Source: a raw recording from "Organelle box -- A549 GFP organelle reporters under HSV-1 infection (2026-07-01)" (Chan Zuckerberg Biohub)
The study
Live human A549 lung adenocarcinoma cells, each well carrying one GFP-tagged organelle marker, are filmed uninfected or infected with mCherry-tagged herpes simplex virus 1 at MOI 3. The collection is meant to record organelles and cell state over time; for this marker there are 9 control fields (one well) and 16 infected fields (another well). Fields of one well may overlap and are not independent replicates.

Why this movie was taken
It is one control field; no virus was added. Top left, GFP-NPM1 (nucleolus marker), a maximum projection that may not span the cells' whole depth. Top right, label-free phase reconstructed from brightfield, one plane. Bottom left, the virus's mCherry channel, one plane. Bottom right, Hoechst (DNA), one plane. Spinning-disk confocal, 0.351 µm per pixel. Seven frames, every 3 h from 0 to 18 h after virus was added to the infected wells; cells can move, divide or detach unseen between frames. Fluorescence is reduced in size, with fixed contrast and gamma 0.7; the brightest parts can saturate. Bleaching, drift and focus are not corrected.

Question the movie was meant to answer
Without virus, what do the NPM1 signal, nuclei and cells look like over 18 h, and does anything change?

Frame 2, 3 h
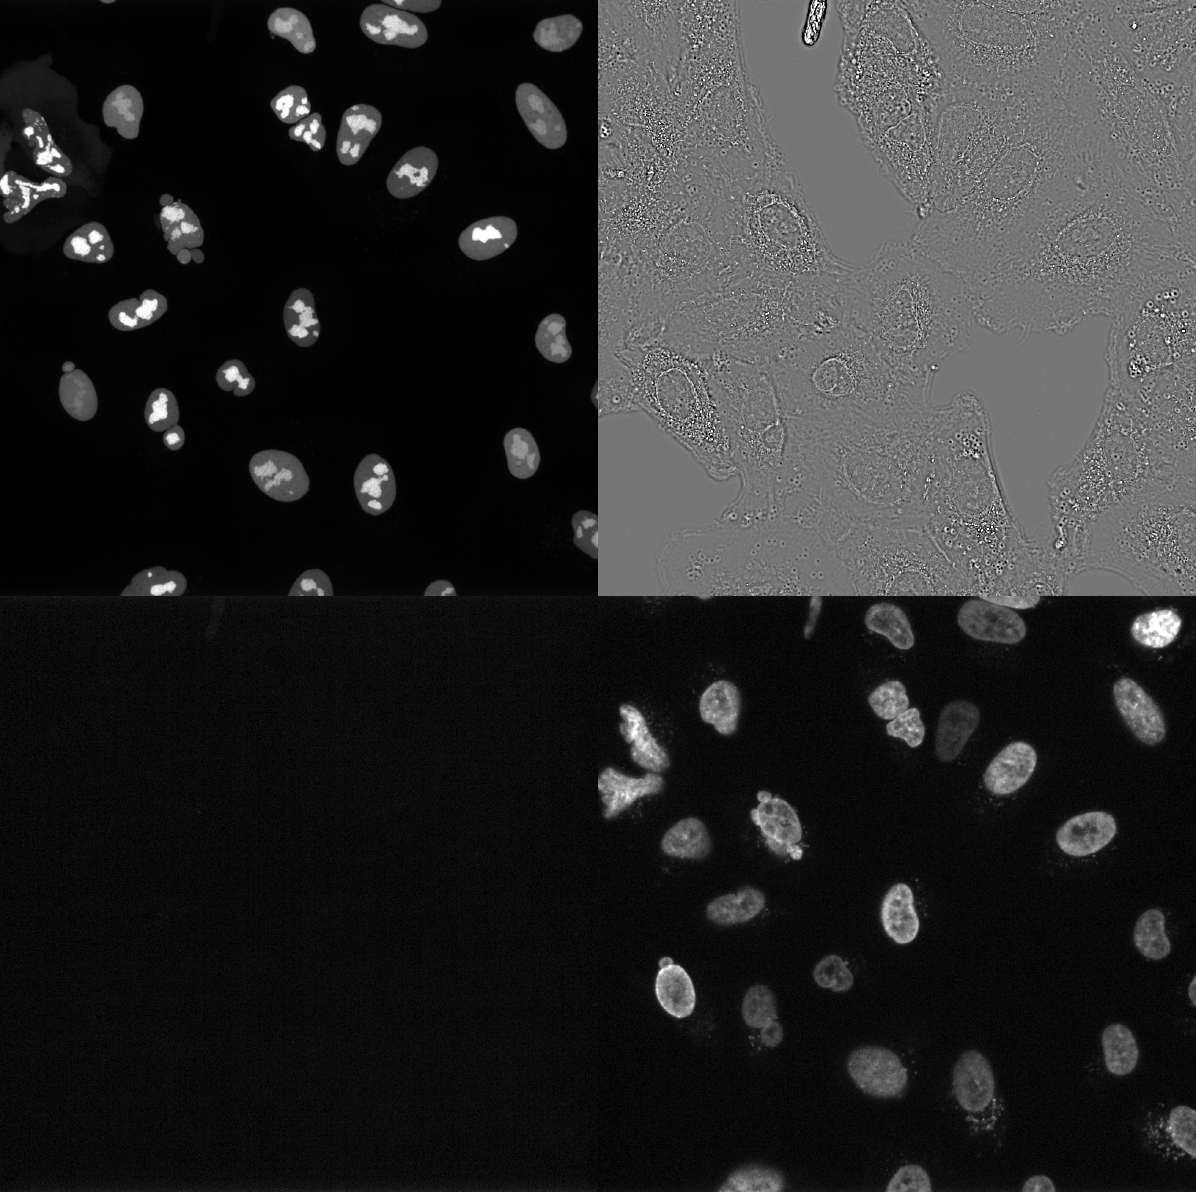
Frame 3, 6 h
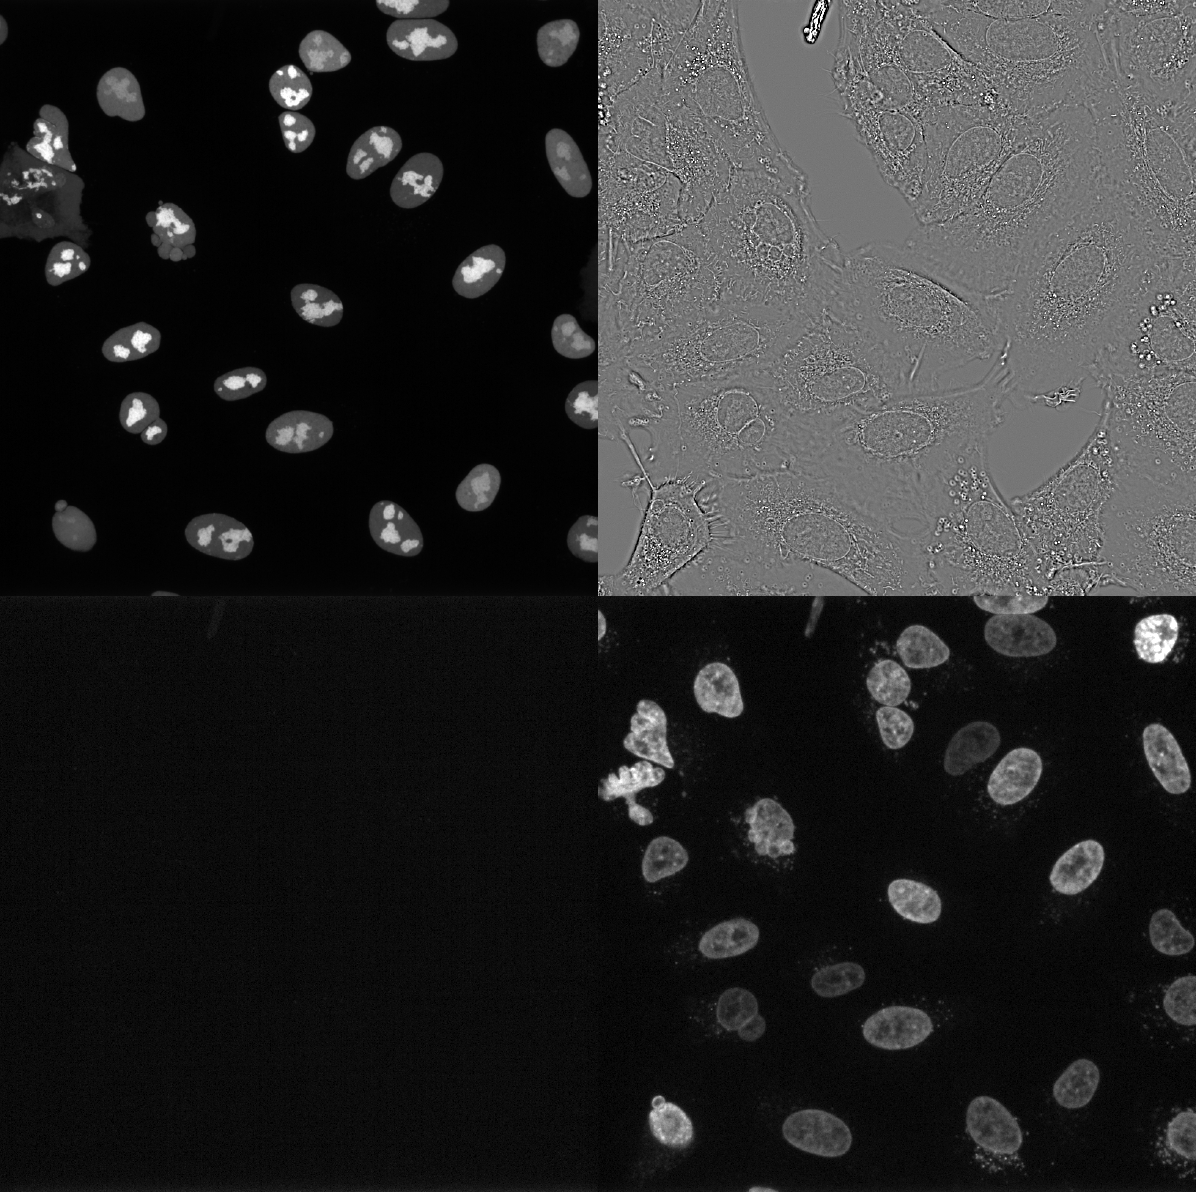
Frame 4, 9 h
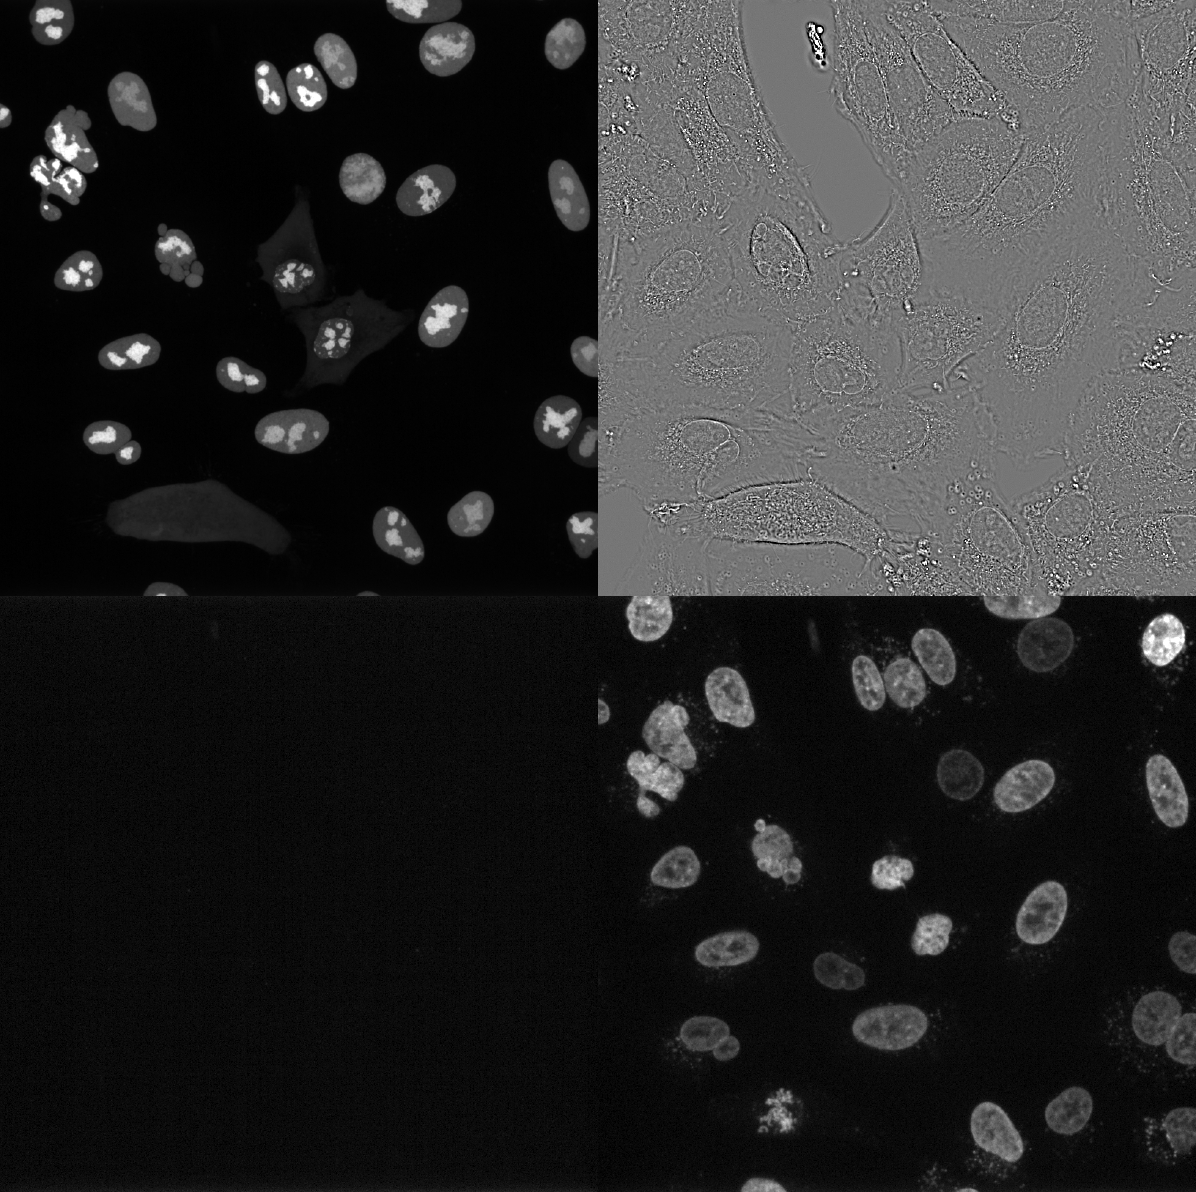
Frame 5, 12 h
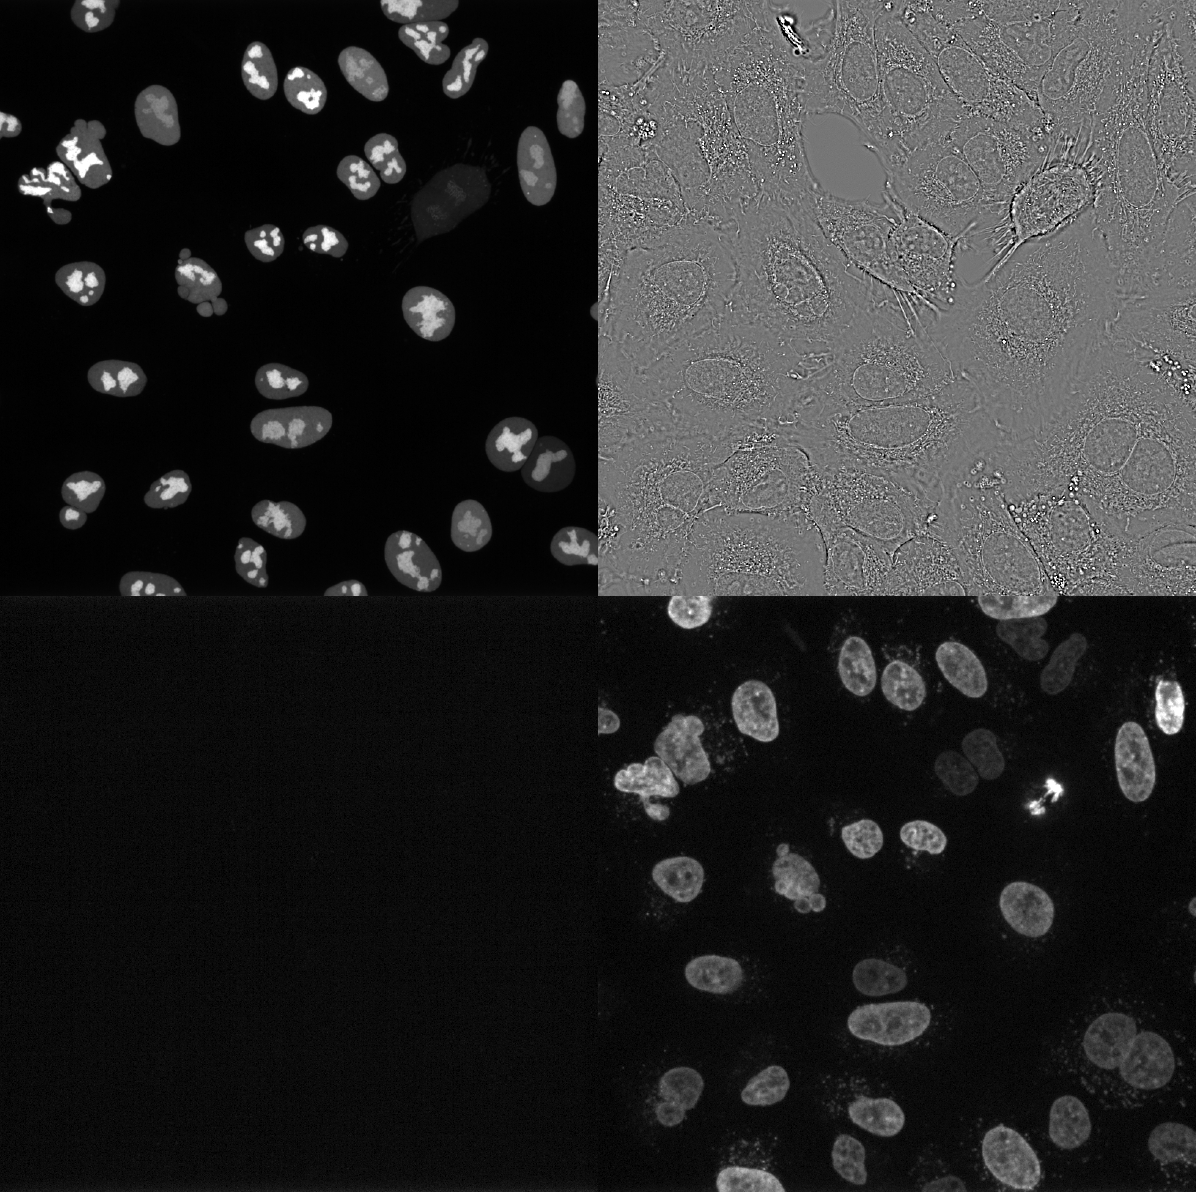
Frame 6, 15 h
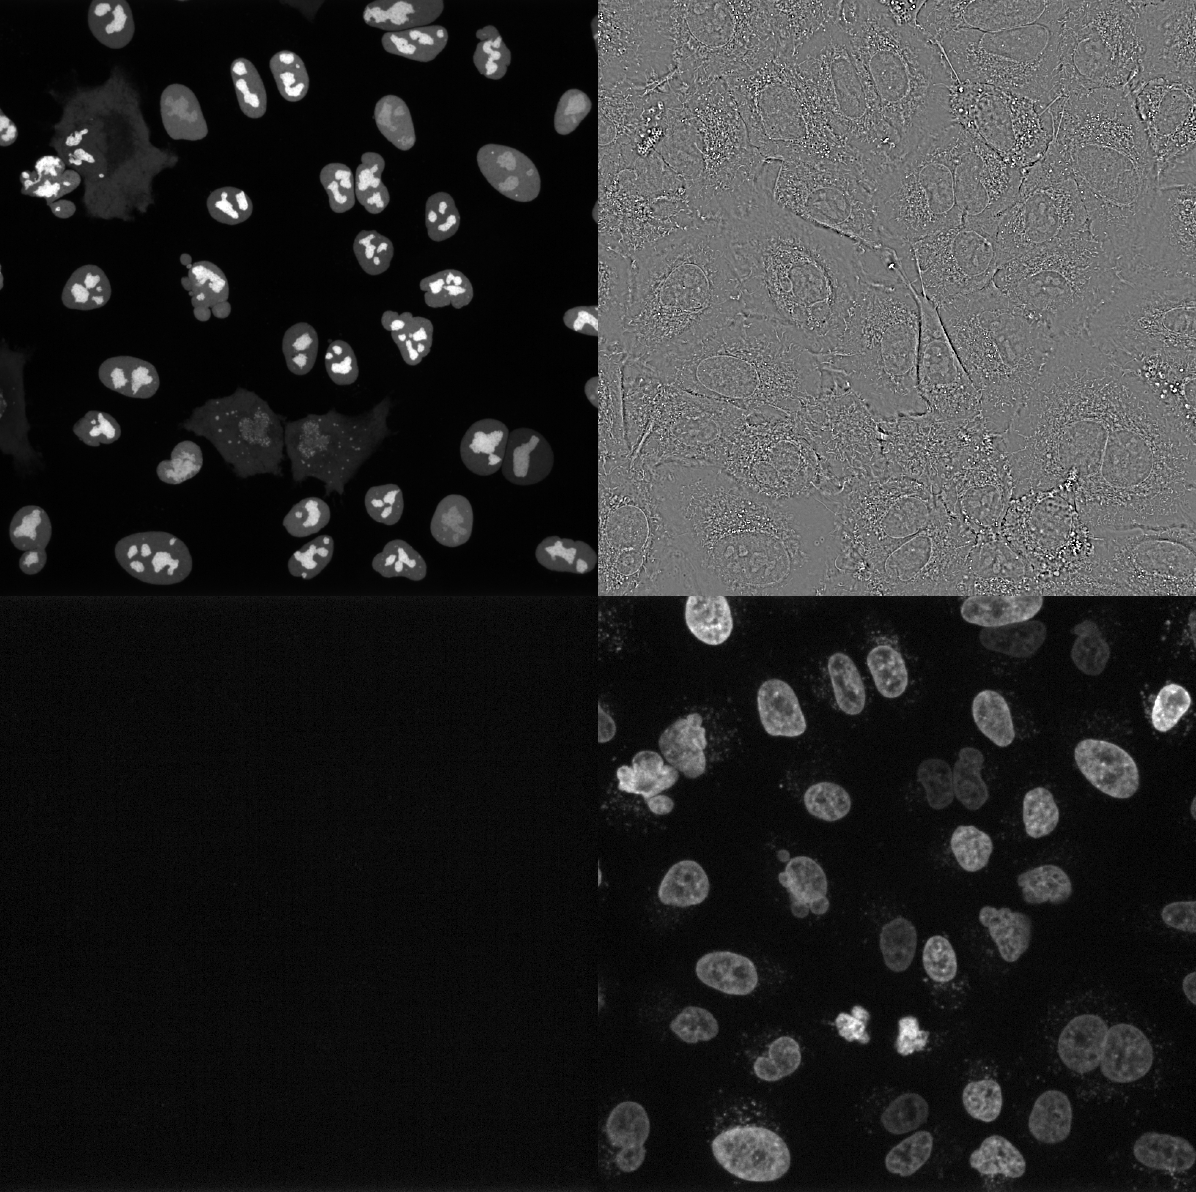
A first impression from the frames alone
Two presumed sister nuclei each lose NPM1 to the cytoplasm and regain it, at different times. Seen: the tailed sister holds NPM1 at 3 h, has about equal nucleoplasm and cytoplasm at 6 h, and is restored by 9 h. The other holds NPM1 at 6 h, floods its cytoplasm at 15 h and is restored by 18 h. Nuclei stay lobed, chromatin stays uncondensed and nucleoli persist during the leaks. Known: blebbed nuclei in other cells rupture and reseal repeatedly (PMC13761373). Inference: one faulty division left both products with fragile envelopes, and nucleolar binding kept part of the NPM1 from leaking. With 3 h sampling, a single 15 h frame could catch a rupture only if leakage and re-import are slow or ruptures are frequent, so the true number may be higher.

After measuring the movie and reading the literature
Two lobed daughter nuclei each leak, then recover
In an uninfected dish, two misshapen nuclei that probably came from one cell division each spilled a fluorescent nuclear protein into their own cell, about nine hours apart, and each had it back in the nucleus at the next three-hourly picture.

What cannot be tested comes first. There is no NLS reporter, rupture marker or lineage imaging, so rupture, sisterhood and cause are inferred. The one comparison available for a shared cause went against a general rule: 0 of 6 other post-mitotic pairs in these control fields leaked later, including a clearly lobed pair followed for 9 h.

What is seen is plain. Both nuclei of one lobed pair (2 of 2) lose GFP-NPM1 to their own cytoplasm for one frame and have it back at the next, nine hours apart. The tailed nucleus goes from 0.177 at 3 h to 0.097 at 6 h and 0.211 at 9 h; its partner goes from 0.191 at 12 h to 0.075 at 15 h and 0.180 at 18 h. Nucleoplasm and cytoplasm are then nearly equal, apart from a darker perinuclear patch in the second cell. Nucleoplasm elsewhere in the field shows no dip at those frames, and the pair's summed GFP differs by at most 3% between 12 and 15 h at nine thresholds. At 18 h it is about 10% lower in most settings, unexplained. The projection and clipped nucleoli make the sum approximate, but would not easily create such a loss in one nucleus.

Mitosis does not explain it. Dividing and newly divided cells also fill with GFP, but here Hoechst stays decondensed and one nucleus is present before and after. The cells flood separately, so this is not a binucleate cell. Transient envelope rupture with repair is the best reading, about 85%. Regulated export is not formally excluded.

Sisterhood is likely. A large Hoechst-bright nucleus at 0 h is replaced by the pair at 3 h, with faint shared cytoplasmic GFP, which qualifies the first reader's 'held' at 3 h. Nucleolar retention is only partial: nucleolar signal fell from 0.97 to 0.65 in one and to 0.44 in the other.

Leaking is not special to this pair. Three other tracked nuclei in the well do it: blebbed nuclei in this field and A_1_8 at 0 h, sealed by 3 h, and one in A_1_5 still leaky at 18 h after leaking at 15 h. That persistence shows how 3 h sampling can catch a leak.

No paper accompanies the record. The nearest paper opened, PMC13761373, already reports repeated rupture of nuclei that bleb within 12 h of mitosis, and PMC8657813 uses a mitotic-checkpoint inhibitor to raise rupture frequency. What remains new is one probable sister pair in which both leaked. A shared inherited weakness is a hypothesis, about even odds for this pair and not supported as a rule.

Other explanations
1. Regulated NPM1 export or nucleolar stress, about 8%. For: NPM1 shuttles (established). Against: near-complete equality in one cell while the touching nucleus is unaffected, reversed by the next frame. Needs an NLS reporter; could not be run.

2. Mitosis or delayed mitotic exit, about 3% for the 6 h and 15 h events. For: mitotic and early-G1 cells here fill with GFP, and one comparison pair still has faint cytoplasmic GFP 3 h later. Against: no condensed Hoechst, no second daughter, and both nuclei held NPM1 before leaking. It is the likely source of the faint 3 h signal.

3. Artefact of projection, drift, saturation or gain, under 2%. Against: the field shows no dip at those frames, and GFP fills one cell-shaped area.

4. Rupture is real but the two leaks have no shared cause, about 40-50% within the rupture reading. For: single nuclei leak here without a leaking partner, and 0 of 6 other post-mitotic pairs, including a lobed one, leaked later. One pair cannot decide.

5. Not sisters, about 10%. Needs frames between 0 and 3 h; none exist.

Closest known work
Nearest opened: PMC13761373. NLS-GFP time-lapse of MEFs (HT1080 for bleb lifetime). Blebs typically form within 12 h of mitosis and lead to repeated rupture (2.2 ruptures per bleb in wild type); rupture plus repair is on the order of 10 min. Same: leak and re-import in misshapen nuclei soon after division. Differs: cell type, reporter, per-nucleus counts; 'sister' and 'daughter' gave no hit. Left as new: only that both products of one probable division leaked, once each, in one A549 pair, seen with NPM1.

PMC8657813 (opened): interphase ruptures (NERDI) and repair in HT1080 by mCherry-NLS; an MPS1 inhibitor, which perturbs mitosis, was used to raise rupture frequency. Same: rupture, re-import, link to disturbed mitosis. Differs: no sister-pair analysis in the passages read.

PMC12669966 (opened; abstract passages only): cell lines differ in bleb-rupture propensity.

PMC6258172 (opened): telomere-crisis review; only a reference-list hit for rupture, so not informative.

PMC11445188, PMC12715200, PMC8928808 (abstracts only): rupture and repair in cancer cells.

PMC12528419 (abstract only): daughter nuclei joined by chromatin bridges are under tension; no bridge is shown here.

From memory, untested: rupture in bridge-connected daughters (Maciejowski 2015) and spontaneous repeated rupture in cancer lines (Vargas 2012). Neither was found in the searches.

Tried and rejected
The automatic ring measurement merged the touching nuclei and diluted the leak (cytoplasm/nucleoplasm 0.34 and 0.12), so seeded watershed and point patches were used, then a split-free budget at nine thresholds. A leak rate per nucleus was not reported: the detector merges touching nuclei, most hits are mitotic or early G1, and fields may overlap. Sister correlation cannot be tested with one leaking pair; the 0 of 6 comparison is short and by eye. Hoechst content as a strict lineage test was rejected (one plane, edge-cut). A chromatin bridge at 3 h was looked for: none resolved.

Could processing make it? GFP is a maximum projection, which can hide depth and overlap and is not a true sum, and bright nucleoli clip, so the budget is approximate. It cannot easily make one nucleoplasm fall by half or more. Gamma was inverted and no averaging over time was used. Three-hour sampling hides the start, duration and number of leaks.

